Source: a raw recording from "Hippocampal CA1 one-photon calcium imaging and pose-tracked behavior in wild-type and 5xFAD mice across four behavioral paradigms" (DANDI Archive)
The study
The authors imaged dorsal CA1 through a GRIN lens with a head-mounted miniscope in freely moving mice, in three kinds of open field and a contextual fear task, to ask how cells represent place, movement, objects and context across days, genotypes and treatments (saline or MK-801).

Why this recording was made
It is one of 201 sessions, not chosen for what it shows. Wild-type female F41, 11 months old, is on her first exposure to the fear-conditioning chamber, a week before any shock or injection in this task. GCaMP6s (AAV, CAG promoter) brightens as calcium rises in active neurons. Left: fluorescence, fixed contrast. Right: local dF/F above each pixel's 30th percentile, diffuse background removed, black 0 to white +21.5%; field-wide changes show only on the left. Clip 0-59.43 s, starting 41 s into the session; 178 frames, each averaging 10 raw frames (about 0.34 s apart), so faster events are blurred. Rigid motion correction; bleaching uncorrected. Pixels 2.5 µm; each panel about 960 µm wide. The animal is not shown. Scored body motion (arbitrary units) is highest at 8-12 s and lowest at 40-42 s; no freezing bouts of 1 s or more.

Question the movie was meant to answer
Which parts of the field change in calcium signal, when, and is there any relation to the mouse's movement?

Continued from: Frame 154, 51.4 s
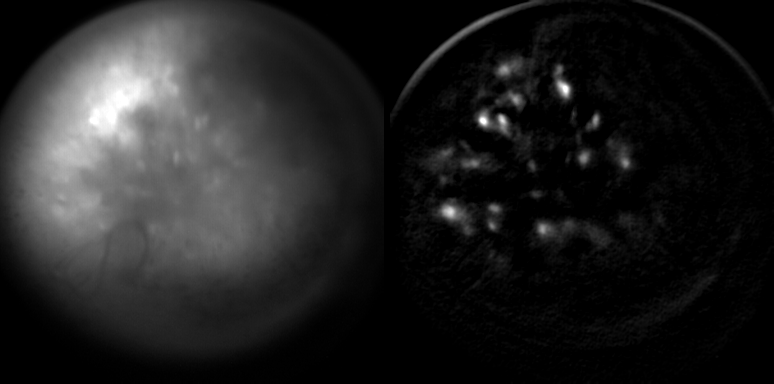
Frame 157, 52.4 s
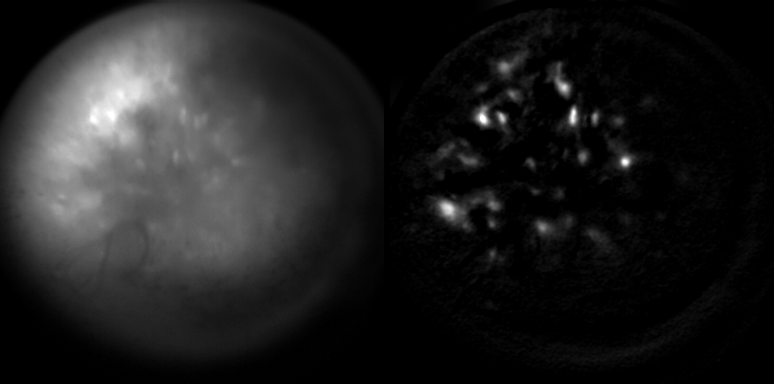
CA1 adds one clear new burst as the shared rise drains. Field-wide fluorescence falls from about 11% above baseline at 51.4 s to 4.5% by 52.4 s, while most of the sharp cells recruited with it stay active. Between the bright elongated cell nearest the rim and a fainter one toward the far side of the field, a slender cell is little more than a faint streak through 51.7 s, lights up within one frame by 52.0 s and is brighter still at 52.4 s, with a matching streak in raw fluorescence. It lies where thin cells fired at 28.9 and 49.0 s, so it is probably the same cell bursting again. The fainter neighbour dims meanwhile, so this is local firing rather than shared gain. A thin line running from the new cell toward a soma-sized source may be a dendrite, but it predates the burst.

Across the field, the cell that sharpened at 51.4 s becomes a compact, intense spot. The rim arc disappears at 51.7 s, so refocusing may sharpen it, but it brightens further by 52.0 s in raw fluorescence too, favouring continued firing.

The lower band breaks up and fades with the arc and the shared signal, so its haze was probably partly tissue shift. Movement rises from 106 at 50-52 s to 221 at 52-54 s as the shared signal falls.

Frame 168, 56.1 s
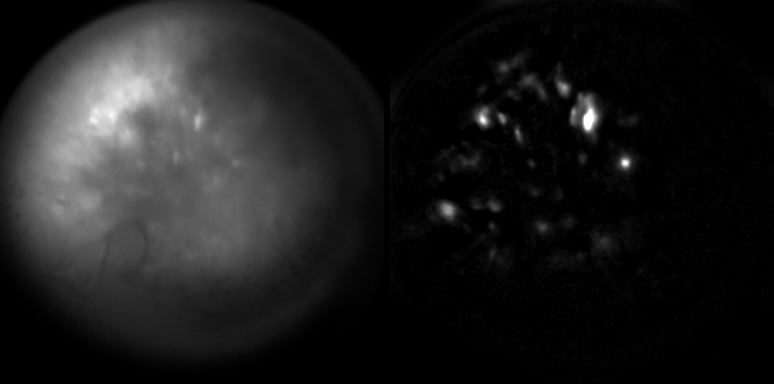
CA1 ignites one strong local burst while most of the broadly recruited group winds down. In the gap between the slender cell that fired at 52.0 s and its fainter neighbour, a source just visible at 53.1 s reaches the display ceiling by 53.7 s and keeps growing in raw fluorescence to 56.1 s. Its centre matches the elongated cell recruited at 27.5 s that surged at 32-34 s, so the same cell is probably firing again, in stages, adding calcium faster than it is cleared. Haze spreads around its rim side, probably from neuropil, neighbouring cells or scattered light, while the slender cell dims.

Near the flank, a thin cell beside the bright pair emerges at 54.4 s, peaks about 54.7 s and weakens slowly by 56.1 s. This could be a brief burst, but the tissue shifts back as it sharpens.

The compact cell across the field dims smoothly from 52.4 to 54.4 s, then regains its full brightness by 55.1 s. A second burst would look like this, but the jump coincides with the same tissue movement, so focus may contribute.

Field-wide fluorescence stays within about 3% of baseline while movement is moderate (221 at 52-54 s, 256 at 54-56 s), so this is a local burst rather than a shared rise.

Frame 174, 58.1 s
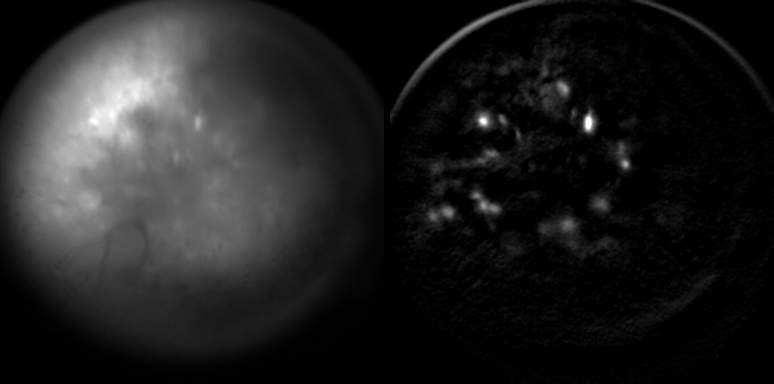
CA1 lets its strongest local burst decay while weaker sources rise toward the vessel loop and lower middle. The cell that burst at 53.7-56.1 s keeps a bright core, but its surrounding haze shrinks steadily to 58.1 s and its raw streak weakens. Its firing has probably slowed, so GCaMP6s is shedding calcium.

Two lobes near the vessel loop strengthen in turn, one by 57.1 s and the other by 57.8-58.1 s, probably neighbouring cells, while the larger flank source beside them dims and looks double. Between these and the cells nearer the rim, a streaky band emerges from 56.7 s, before the rim arc is strong, fitting neuropil or deeper cells. Lower-middle sources rise at 57.8 s, when the arc is weak, favouring calcium over refocusing; their blur suggests depth.

Haze beside the compact rim-side cell also appears then, but its spread at 58.1 s, like the new lobe beside the compact cell across the field, coincides with the returning arc and is less certain.

Field-wide fluorescence rises to about 7% above baseline by 58.1 s, while movement is vigorous (567 at 56-58 s). This smaller shared rise comes during movement rather than in a pause, so a quiet moment is not required for one.

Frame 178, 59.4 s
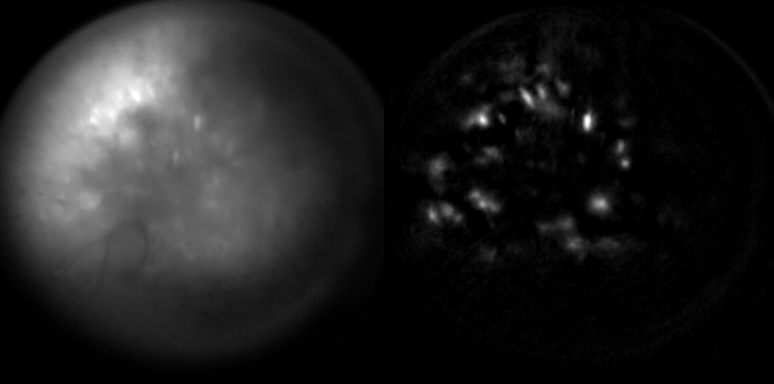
CA1 ends the clip by recruiting two neighbouring cells while its last strong burster stays bright. Between the bright flank cell and the compact rim-side cell, a slender source emerges from 57.8 s, is a streak at 58.4 s, then climbs through 59.4 s. It lies exactly where the flank's elongated cell peaked at 5.0-5.7 s, so it is probably that cell firing again after more than 40 s of quiet. A shorter one beside it separates from haze at 59.1 s and brightens further. Both keep rising after the rim arc has gone, so bursts filling GCaMP6s with calcium explain them better than refocusing.

A lower-middle source strengthens until about 58.8 s and then gains only slightly, while a hazy flank patch grows more slowly, probably deeper cells or neuropil. The streaky band breaks up as the arc leaves, so tissue shift probably contributed to it.

Across the minute, small groups took turns, and four larger field-wide rises swept through the same cells and neuropil. Each crested when movement was low (14-16, 22-24, 40-42 and 50-52 s), but two other quiet spells had none, and field-wide fluorescence stays about 3-6% up here with movement at 288. This suggests a link with pauses without establishing one.

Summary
CA1 pyramidal cells receive CA3 and entorhinal input, while local inhibition limits how many fire. When a cell bursts, calcium fills GCaMP6s and then clears over about a second or more, so each glow reports recent spiking. Through this minute CA1 worked in two modes: small groups of cells took turns, and four field-wide rises swept over them.

The middle pair present at 0 s faded over about 13 s. The first field-wide rise began at 12.8 s and peaked at 11% at 14.8 s; beside it a compact cell overtook its elongated neighbour by 15.8 s. The largest, 18% at 23.2 s, came with several separated cells firing at 22.5-22.8 s; these then diverged, and an intense elongated cell stayed active. An adjacent cell joined at 27.5 s and surged at 32-34 s. A third rise peaked at 14% at 41.6-42.0 s as the intense cell burst again and a close neighbour followed at 41.3 s. A fourth peaked at 11% at 51.4 s with staggered recruitment. The 27.5 s cell fired strongly again at 53.7-56.1 s, and two more cells rose by 59.4 s.

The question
Where and when: in scattered soma-sized sources, mostly along the flank, toward the rim and around the middle, with dimmer sources in the lower field, and four times across the whole field. The field-wide rises show only in raw fluorescence, because the dF/F panel removes them. Regions rose by different amounts, and the signal stayed high after the tissue had shifted back (15.1 and 23.2 s), so displacement cannot explain them all; they probably come from neuropil and deeper cells. New local onsets clustered in the same moments. Hazy bands and texture that come with the rim arc, as at 49.7 s, remain poor evidence.

Relation to movement: suggestive, and inverse. The four rises crested in 2-s bins with movement of 135, 95, 75 and 106, against a median near 265, while the most vigorous period (8-12 s) brought no field-wide rise. Shifting the two records against each other by 2-s steps gave no better match in any other alignment. But the pattern was noticed after looking, quiet bins at 30-32 and 34-36 s had no rise, and a smaller one at 58 s followed vigorous movement. Two rises started before movement fell, so they may follow the end of a bout. In other wild-type recordings of this dataset the sign was weak in one and reversed in two. No cause is established.

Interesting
The field-wide rises may be shared input at pauses. Published work differs: in novel exploration CA1 pyramidal cells fired faster when mice were immobile (PMC12517686), whereas one-photon calcium events were more frequent in running (PMC6435325). The rises spread across the field within about a second, unlike the slow, 200-300 µm calcium microwaves caused by AAV indicator expression (PMC11265795). Changes in illumination, blood volume or focal depth are not excluded. Simultaneous field potentials and a calcium-insensitive reference channel would decide. Confidence in the rises is high, in the cause low.

Cells came back. The cell at 53.7-56.1 s matches the one recruited at 27.5 s; the slender cell at 52.0 s matches sources at 19.8 and 28.9 s; the one at 59.4 s matches the flank cell of 5 s. They may fire on returning to a place or behaviour. I am fairly confident of the matches, less of the meaning; source extraction aligned with tracked position would test it.

The intense elongated cell stayed above baseline from 22.5 s to beyond 49 s, far longer than one GCaMP6s transient. It fired at least three bursts (22.8, 28.5 and 40-42 s), so repeated firing explains much of this; an interneuron or abnormal calcium handling is possible. Cell-type labelling could decide.

